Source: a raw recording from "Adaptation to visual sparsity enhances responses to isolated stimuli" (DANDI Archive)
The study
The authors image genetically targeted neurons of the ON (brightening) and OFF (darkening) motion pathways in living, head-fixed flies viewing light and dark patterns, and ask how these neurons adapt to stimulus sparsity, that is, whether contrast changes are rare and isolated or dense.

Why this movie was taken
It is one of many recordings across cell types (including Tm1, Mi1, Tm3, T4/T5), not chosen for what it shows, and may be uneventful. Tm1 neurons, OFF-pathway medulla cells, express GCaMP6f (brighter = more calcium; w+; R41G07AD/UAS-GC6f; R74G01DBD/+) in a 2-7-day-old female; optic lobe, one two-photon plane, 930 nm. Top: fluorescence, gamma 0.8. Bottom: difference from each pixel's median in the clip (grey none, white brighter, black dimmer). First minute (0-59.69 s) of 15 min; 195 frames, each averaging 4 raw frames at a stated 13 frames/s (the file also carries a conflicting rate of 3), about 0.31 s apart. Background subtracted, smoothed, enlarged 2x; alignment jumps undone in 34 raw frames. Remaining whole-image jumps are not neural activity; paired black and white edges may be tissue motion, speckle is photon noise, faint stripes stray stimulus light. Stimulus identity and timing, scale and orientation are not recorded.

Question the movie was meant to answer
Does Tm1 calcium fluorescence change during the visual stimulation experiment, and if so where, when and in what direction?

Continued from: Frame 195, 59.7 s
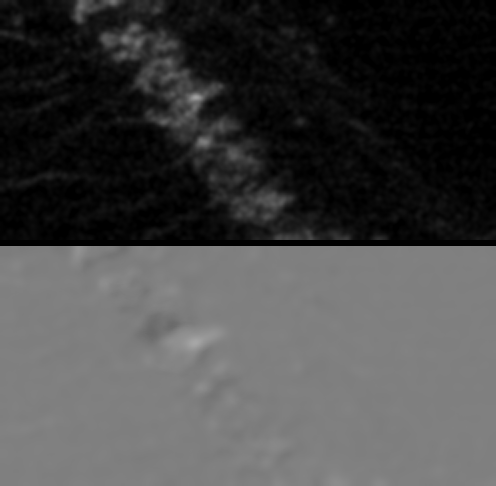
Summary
Tm1 neurons carry OFF signals, roughly one cell per visual column. In other work L2 drives Tm1, which synapses onto T5 (PMC4496578), and Tm1 terminals respond to dark but not bright bars (PMC8371135). GCaMP6f reports the resulting calcium. Here neighbouring Tm1 arbors formed a band with neurites, probably axons, on one side.

Calcium rose in brief episodes that mostly cleared within 1-2 s, as expected when entry stops and extrusion dominates. Four neighbouring columns rose together at 4.6 s. Nine shared responses followed, 5.8-6.5 s apart, and alternated in order every time: from the near end at 7.4-7.7, 19.4-19.7, 31.7-32.3, 43.7-44.0 and 56.0-56.3 s, and from the far end at 13.2-13.5, 25.2-25.5, 37.5-37.8 and 49.5-49.8 s.

Between these, columns responded locally, such as the third at 15.4-15.7 s and the second at 48.0 and 59.1 s. Neurites often brightened with their arbors. By 59.7 s most columns were near rest, with one small rise in the fourth clump.

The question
Yes, Tm1 fluorescence changes, mainly upward and transiently. Rises occur in the arbors, in single columns or most of the band, and in neurites. At the strongest passes arbors brighten several-fold over rest. The band shifts slightly during many passes, but the rises remain when this is allowed for. The clearest frames are 13.2-13.5, 15.7, 19.4-19.7, 25.2-25.5, 44.0 and 49.5-49.8 s. Falls are mostly returns toward rest. Dips below the median are small and confounded by movement or by frequent activity raising the median, so inhibition is not shown.

The movie answers where, when and in what direction clearly. Its link to stimulation is indirect: a Tm3 recording from another fly, also starting at the beginning of an equally long experiment, rises within 0.4 s of all nine shared responses, so these are very probably driven by a common stimulus. Which contrast triggered them, and adaptation to sparsity, cannot be tested without the stimulus record.

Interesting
1. The sweeps alternate direction about every 6 s. A pattern moving back and forth across the eye is likely (high confidence that it is stimulus-driven, moderate about its form). The ON cells Tm3 and Mi1, in other flies, show the same rhythm, so the pattern probably carries both dark and bright borders. Another Tm1 recording, of a different length, lacks it and for a while pulses about every 2 s, so the rhythm is not a fixed property of Tm1. The 4.6 s response falls outside the rhythm. Test: align all frames with the stimulus record and map receptive fields.

2. Parts of one clump act separately: the fifth's spot and branch are active without the opposite part at 4.6 and 26.5 s and outlast it at 45.8 s, and the fourth's far-side branch rises without the neurite-side arm at 34.2, 44.9 and 59.7 s. Two cells may overlap, or one arbor may have local calcium domains (moderate confidence that the parts are functionally distinct, low about which). Test: sparse labelling with volumetric imaging.

3. Second and third columns often rise alone, between sweeps. This could be local darkening, spontaneous input or unequal excitability (low confidence about cause). Test: record in darkness, then give each column identical flashes.

